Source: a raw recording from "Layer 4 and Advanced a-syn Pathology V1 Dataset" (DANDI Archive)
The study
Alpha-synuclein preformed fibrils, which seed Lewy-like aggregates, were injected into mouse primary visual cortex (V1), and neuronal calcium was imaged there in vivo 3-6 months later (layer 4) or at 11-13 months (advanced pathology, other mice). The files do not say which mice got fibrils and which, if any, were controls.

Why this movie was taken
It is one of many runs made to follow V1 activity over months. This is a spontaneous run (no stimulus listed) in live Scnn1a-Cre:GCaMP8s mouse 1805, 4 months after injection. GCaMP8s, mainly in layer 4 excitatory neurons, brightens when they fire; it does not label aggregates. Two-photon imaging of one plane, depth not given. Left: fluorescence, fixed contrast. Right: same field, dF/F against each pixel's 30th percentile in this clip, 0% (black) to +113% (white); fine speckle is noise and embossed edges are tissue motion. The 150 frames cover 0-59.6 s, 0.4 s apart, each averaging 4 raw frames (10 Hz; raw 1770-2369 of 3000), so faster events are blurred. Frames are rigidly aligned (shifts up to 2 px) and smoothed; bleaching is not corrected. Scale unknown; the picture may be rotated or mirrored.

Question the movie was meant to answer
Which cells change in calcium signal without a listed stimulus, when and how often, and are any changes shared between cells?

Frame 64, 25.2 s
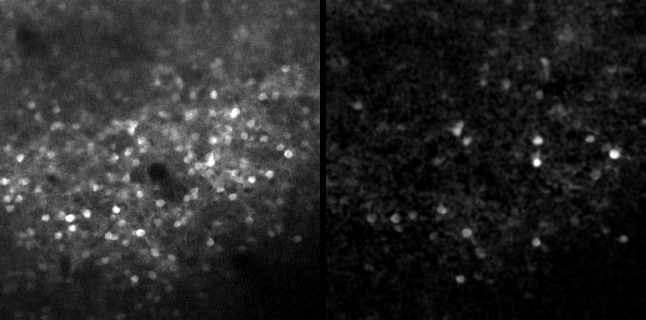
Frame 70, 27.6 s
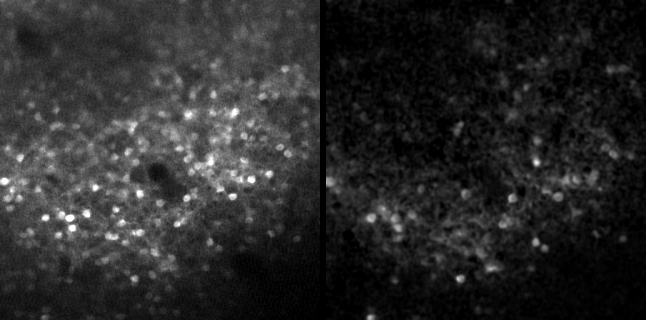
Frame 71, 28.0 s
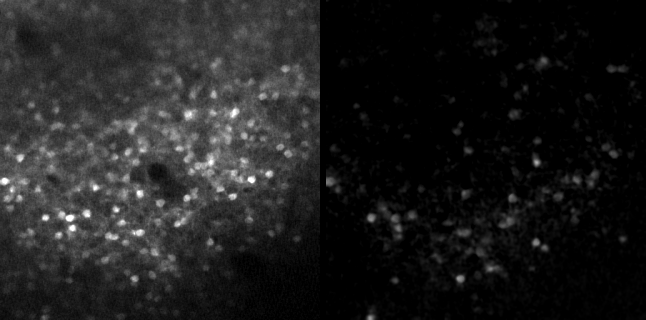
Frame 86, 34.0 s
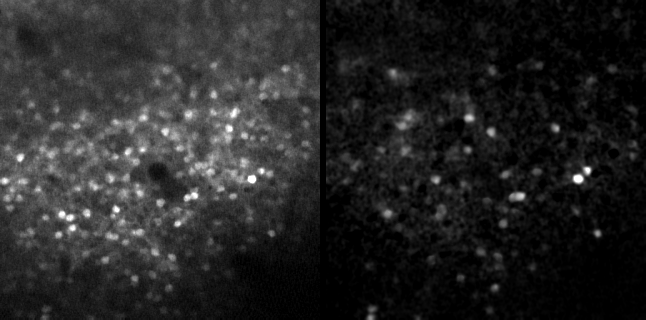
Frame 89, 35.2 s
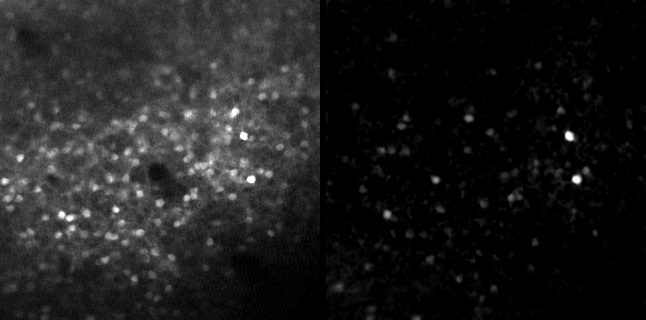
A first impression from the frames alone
A similar set of scattered neurons is active at 25.2 s and again at 45.6 s. Seen: in the stills, at least six separated sites stand out at both times, including the doublet, both members of the deep pair, the edge cell, a soma below the vessel and a cell of the row. The match is partial: a neighbour joins the deep pair at 44.8-45.6 s and the left-edge cells differ. The notes described these as separate local events and did not link them. Known: recurring spontaneous ensembles are reported in mouse V1. Inference: this may be one loosely repeating assembly that adds or drops members, or several frequently active cells meeting by chance.

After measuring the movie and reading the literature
The same cells glow in two slow bouts
In this one-minute recording of mouse visual cortex, 11 of 217 cells are bright at both 25 and 45 seconds, about twice as many as independently active cells would give, but only 4 of the 11 clearly switch on just before both moments, so one group firing twice is not established.

Tests that could not be run come first: a search of all 3000 raw frames, the same cells on another day, and comparison with behaviour. Without them a repeating assembly cannot be established or excluded.

The observation is correct. The named sites are well above noise at both 25.2 s and 45 s, and the stated mismatches are real. Of 217 cells, 22 and 31 exceed 0.25 dF/F in the two windows and 11 are shared, against 5.6 expected when each cell's trace is shifted in time (p=0.011). After regressing shift, image quality and neuropil, the overlap is significant only at the lowest of three thresholds (p=0.023, 0.054 and 0.41).

Is it one group firing twice? The evidence is mixed. These are busy cells, active in 38% of frames against 13% for others, and as a group they form two broad humps. At each moment about half or more had just switched on: 7 of 11 at 24.0-25.2 s, and 6 of 11 at 43.2-44.4 s. But only 4 of 11 did so both times, against 1.1 expected (p=0.020; p=0.115 once the large overlap is granted). Onset overlap is at chance in broad windows (6 versus 5.2) and not significant in five narrow ones, two of them borderline. Other moments match better.

The 11 cells also vary together outside these windows. That is ordinary here: 13 of 24 comparable window pairs do so as strongly. In the strictest version, with block means removed and whole bouts left out, the raw effect loses significance (p=0.12), though it returns after regression (p=0.003).

My reading, an inference at about 50%, is slow shared modulation of a busy subpopulation. A small reactivated core takes about 25%. The cause is untested.

Could processing or movement have produced it? Averaging four frames blurs onsets to 0.4 s, which cannot create cells but hides fine timing. The 60 s excerpt holds only two humps, and its own 30th percentile sets the baseline. One plane cannot exclude depth shift: movement, quality and neuropil measures explain 43% of the group signal, slightly above shifted controls, and the deep pair almost disappears when dim. Against that, the edge cell stays visible in place and the main texture map looks like cells.

In the other movies, matching patterns 15-25 s apart exceed shifted traces in 3 of 4 raw and 4 of 4 after regression, but strong overlap occurs in 1 of 4. This cell set itself could not be followed.

The nearest paper opened, PMC8376248, shows recurring spontaneous ensembles with changing members in layer 2/3. What remains new is a weak layer 4 example. Nothing can be tied to fibrils.

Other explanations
1. A discrete assembly, or a small core, reactivated twice: about 25%. For: 4 of 11 paired starts (p=0.020), 11 shared cells versus 5.6, co-variation outside the windows. Elsewhere in this movie one window pair (frames 92 and 133) shares 9 onsets, z maximum 4.34 (p=0.01; by raw count p=0.095), so repeated onsets may occur, but not at this pair (z 2.57). Against: 7 of 11 lack paired starts; onset-window tests are not significant; other moments match better.
2. Independent busy cells meeting by chance: about 10%. For: activity rate alone raises expected overlap from 3.1 to 5.6; picked by eye; p=0.11 and 0.41 at the strictest threshold. Against: p=0.011 and held-out co-variation.
3. Depth or lateral motion, or neuropil: about 15% as main cause. For: shift, quality and neuropil explain 43% of the group mean (shifted 95th percentile 39%), texture components 81% (51%); the group mean correlates 0.5 with frame quality and -0.3 with vertical shift; the deep pair nearly vanishes when dim. Against: the leading texture map is soma-like spots with gradient correlations of only 0.05 and -0.03; the edge cell stays visible in place when dim; held-out co-variation survives regression.
4. Fibril effect: not assessable.

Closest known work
Nearest: PMC8376248 (passages opened): spontaneous ensembles in awake mouse visual cortex, found from co-activation and frame similarity with circular-shift controls; many recur with kept and replaced members. Same: partial recurrence in spontaneous V1. Differs: layer 2/3, GCaMP6, longer sessions, formal detection. Left as new here: only a weak layer 4 example over one minute.
PMC4338011 (opened): weak spontaneous pair correlations in V1 that fall with distance; layer 2/3, dye.
PMC8643497 (opened): fibril-injected mice, more spontaneous activity in somatosensory layer 2/3; pair correlations raised during whisking, not when stationary; controls known.
PMC6971207 (opened): Scnn1a-Cre layer 4 imaging in V1, stimulus plasticity, not ensembles.
PMC9197391 (opened): layer 2/3 ensemble formation in slices; background.

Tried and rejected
First registration failed on an argument error and was rerun. Field matching of the other 1805 movies failed. Rise-vector similarity: raw 0.29 (p=0.005), after shift and quality 0.20 (p=0.03), after adding neuropil 0.10 (p=0.17), after adding texture 0.19 (p=0.03): inconsistent, not relied on. Texture components hold cell signal, so they are not pure motion regressors. Planting 2 extra repeats was detected in 40 of 40 runs, but the real data already sat near the threshold, so this does not prove that a small core would be seen from nothing. Not possible here: template search across all 3000 raw frames and in the same field on other days; behavioural regression.

